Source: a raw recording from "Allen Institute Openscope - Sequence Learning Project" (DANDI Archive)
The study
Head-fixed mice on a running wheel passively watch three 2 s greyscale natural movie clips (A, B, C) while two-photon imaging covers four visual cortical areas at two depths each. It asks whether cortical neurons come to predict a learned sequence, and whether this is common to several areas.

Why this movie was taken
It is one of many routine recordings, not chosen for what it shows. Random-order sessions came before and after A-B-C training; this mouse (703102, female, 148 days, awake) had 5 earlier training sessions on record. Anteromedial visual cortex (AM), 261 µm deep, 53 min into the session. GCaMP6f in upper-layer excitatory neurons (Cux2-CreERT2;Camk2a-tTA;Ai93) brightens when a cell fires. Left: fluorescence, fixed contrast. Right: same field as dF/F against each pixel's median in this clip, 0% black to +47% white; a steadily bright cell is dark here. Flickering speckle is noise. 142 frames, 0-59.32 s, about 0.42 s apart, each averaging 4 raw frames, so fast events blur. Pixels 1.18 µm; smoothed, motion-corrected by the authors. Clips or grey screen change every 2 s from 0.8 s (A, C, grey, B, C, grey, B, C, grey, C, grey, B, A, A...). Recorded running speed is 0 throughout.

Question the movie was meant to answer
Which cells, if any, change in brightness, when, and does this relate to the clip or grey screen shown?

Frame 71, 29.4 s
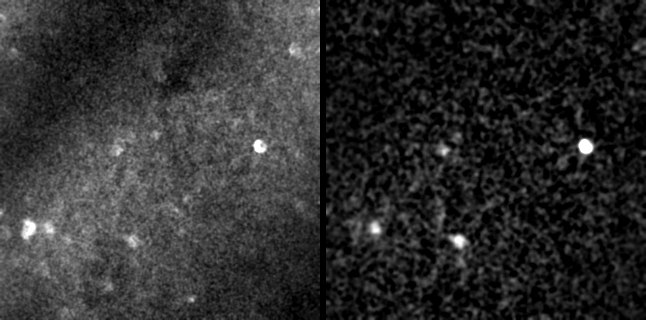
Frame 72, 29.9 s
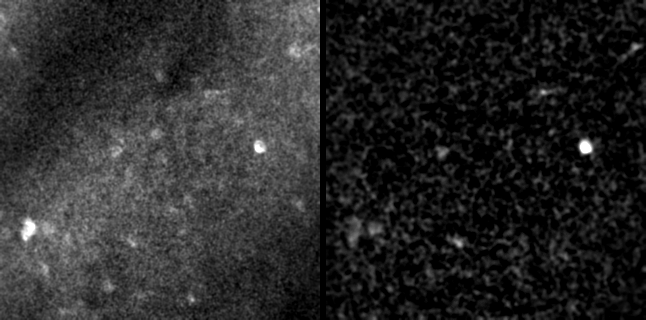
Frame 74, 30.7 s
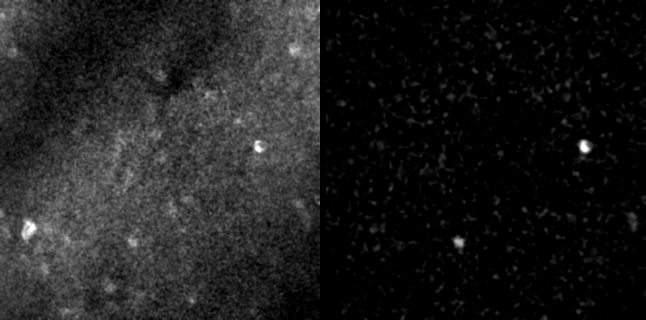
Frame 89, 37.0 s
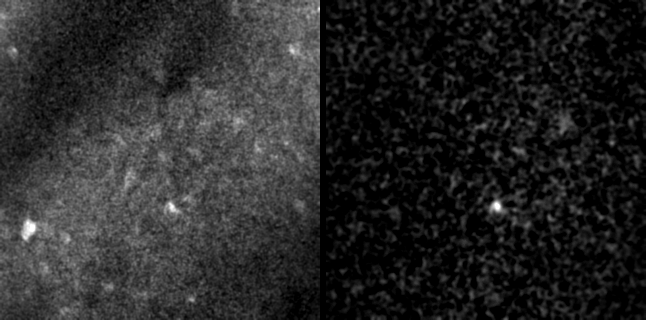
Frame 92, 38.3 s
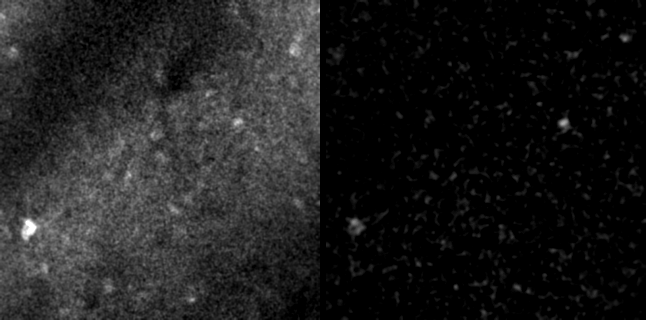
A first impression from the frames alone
A cell left of centre is raised 0.5-0.7 s into B in all three A-to-B transitions, the trained order. Frames: the same position, within about 2-3 µm, is raised at 29.4, 55.5 and 59.3 s, each 0.5-0.7 s into a B that directly followed A. It does not stand out at a similar delay in the displayed Bs that followed grey (7.6, 13.5, 23.6, 45.4, 49.2 s). My notes called this cell unselective because they pooled all Bs, without sorting by the preceding clip. Exceptions: a left-of-centre cell fired at 39.5 s, 0.7 s into a C that also followed A, probably this cell, and one fired later in a B after B (32.4 s). It is not raised at 3.4 s in the first A-to-C. So it may report 'a clip that follows A', B after any clip rather than after grey, or the learned A-B transition. Inference: history dependence in a single cell is what the study looks for, but three transitions are few and the 59.3 s rise is modest.

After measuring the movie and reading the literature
One cell's sparse firing matched three A-to-B switches
In a one-minute recording, one mouse visual-cortex cell lit up about half a second into clip B all three times B followed A and in none of six other Bs, but it fired most strongly once when C followed A, also fired in blank screens, and was silent in a minute recorded the next day, so a learned A-to-B signal is not shown.

The deciding test could not be run: this cell across the full random-order session and before training. The nearest available test, the same cell for one minute next day, came out against: B or C after A evoked 0 of 5 responses. Only one of those was A-to-B, so it weighs more against "anything after A" than against A-to-B itself.

What is seen: one ring-shaped cell left of centre brightens 0.5-0.7 s into B in 3 of 3 A-to-B transitions (dF/F 0.23, 0.17, 0.11; z 6.3, 4.6, 3.0) and in 0 of 6 other scorable Bs (maximum z 1.9). The events share a footprint, separate from the neighbour that lights at 40.4-40.8 s, and survive changes of ROI size and neuropil correction. The third is a single frame, the last of the file; without it the split is 2/2 against 0/6.

The cell is not exclusive to A-to-B. Five of its eight events fall elsewhere: the largest in C after A (39.55 s, z 17.5, partly saturated), others late in C, in grey after C, and late in B after B. Grouped as B or C after A, it responds in 4 of 5 against 0 of 10 otherwise, but this grouping came after seeing the data. A-to-A and A-to-grey gave nothing.

The statistics point both ways. For this cell alone, random placement of its events gives such a split with p 0.0005, and 0 of 132 shifts of its trace did. After allowing for 47 candidates, several pairs and delays, shifted data give at least one such cell in 7-19% of shifts at z>2 to 3. At a lenient z>1.5 the field holds three selective cells, more than chance (P 0.03), only one of them A-to-B. There is no population-wide enhancement for A-to-B, and the two other-animal movies show no excess of such cells.

Next day the cell is visible with lower noise and silent, while its neighbour fires strongly. Imaging depth differs by 4 µm in the record.

The cause is untested. By inference, sparse, unreliable firing that coincided with three transitions is most likely (about 60%), as known for V1 and natural clips (PMC8397750). Dependence on the preceding image without learning is the main rival (about 25%; compare PMC2860500). Learning is about 5%. Averaging of raw frames blurs latency but would not create dependence on the preceding clip; the short excerpt, with three A-to-B transitions, could. No claim is made beyond this cell and minute.

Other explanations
1. Untrained dependence on the preceding image (a response to B or C boosted after A). About 25%. For: 4 of 5 against 0 of 10. Against: first A-to-C misses; next day 0 of 5 (4/5 against 0/5, Fisher p 0.048).
2. Learned A-to-B transition signal. About 5%. For: A-to-B is the trained order; 3 of 3. Against: largest response is to an untrained order; no pre-training data for this cell; its one A-to-B next day is blank.
3. Slow state or gain change. About 8%. For: events cluster at 4-13, 29-40 and 55-59 s, with the Bs at 44.8 and 48.8 s in a quiet stretch. Against: B at 12.8 s follows directly after firing. Running is 0; pupil not available, so arousal is untested.
4. Artefact. About 2%. Neighbour, neuropil, motion and repeated frames tested and not supported. The movie averages 4 raw frames and is a 59 s excerpt of a session of about 66 min: averaging can blur latency by about 0.4 s and hide brief events, but it would not create a difference that depends on the preceding clip. The excerpt could well produce it, because it supplies only three A-to-B and cuts the last one after 0.52 s.

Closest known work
Nearest: PMC8397750 (opened, passages): mouse V1 L2/3 neurons answer natural clips in sparse, well-timed but stochastic episodes with gain unstable across weeks. Same: sparse, variable movie responses. Differs: V1, weeks, no test of the preceding clip in the passages read. Left as new: only the unproven gating by the preceding clip, in one AM cell.
PMC10849505 (opened, passages): V1 L2/3 after training on ABCD gratings; omission responses grew, substitution responses did not. Differs: V1, 250 ms gratings, mostly population-level.
PMC12803279 (opened, passages): global and local context in V1 with AAAA-B. Differs: V1, gratings, oddballs.
PMC2860500 (opened, passages): anaesthetized ferret areas 17/18; early response encodes B minus A, hence depends on the preceding image. Differs: species, multiunit, first 90 ms.
PMC9981605 (abstract only): expectation violation raises gain in V1.
None of those read reports an AM cell answering a natural clip only after its trained predecessor.

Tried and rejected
Neighbour bleed, neuropil, motion, duplicate frames: not supported. A first field-wide search at z>2.8 with wider windows missed this cell (frame 142 scored 2.7 with a disc ROI), so its verdict depends on threshold; its permutation p is not used and a rank-based test replaced it. Population mean of 47 candidates: A-to-B 0.84, 0.37, 0.33 against grey-to-B 0.25-0.99, no field-wide enhancement. A-to-B-exclusive search in rec_16015800 is uninformative with one A-to-B (chance 17 cell-bin hits). Positive control: the same extraction finds the neighbour's event next day, z 16.5.

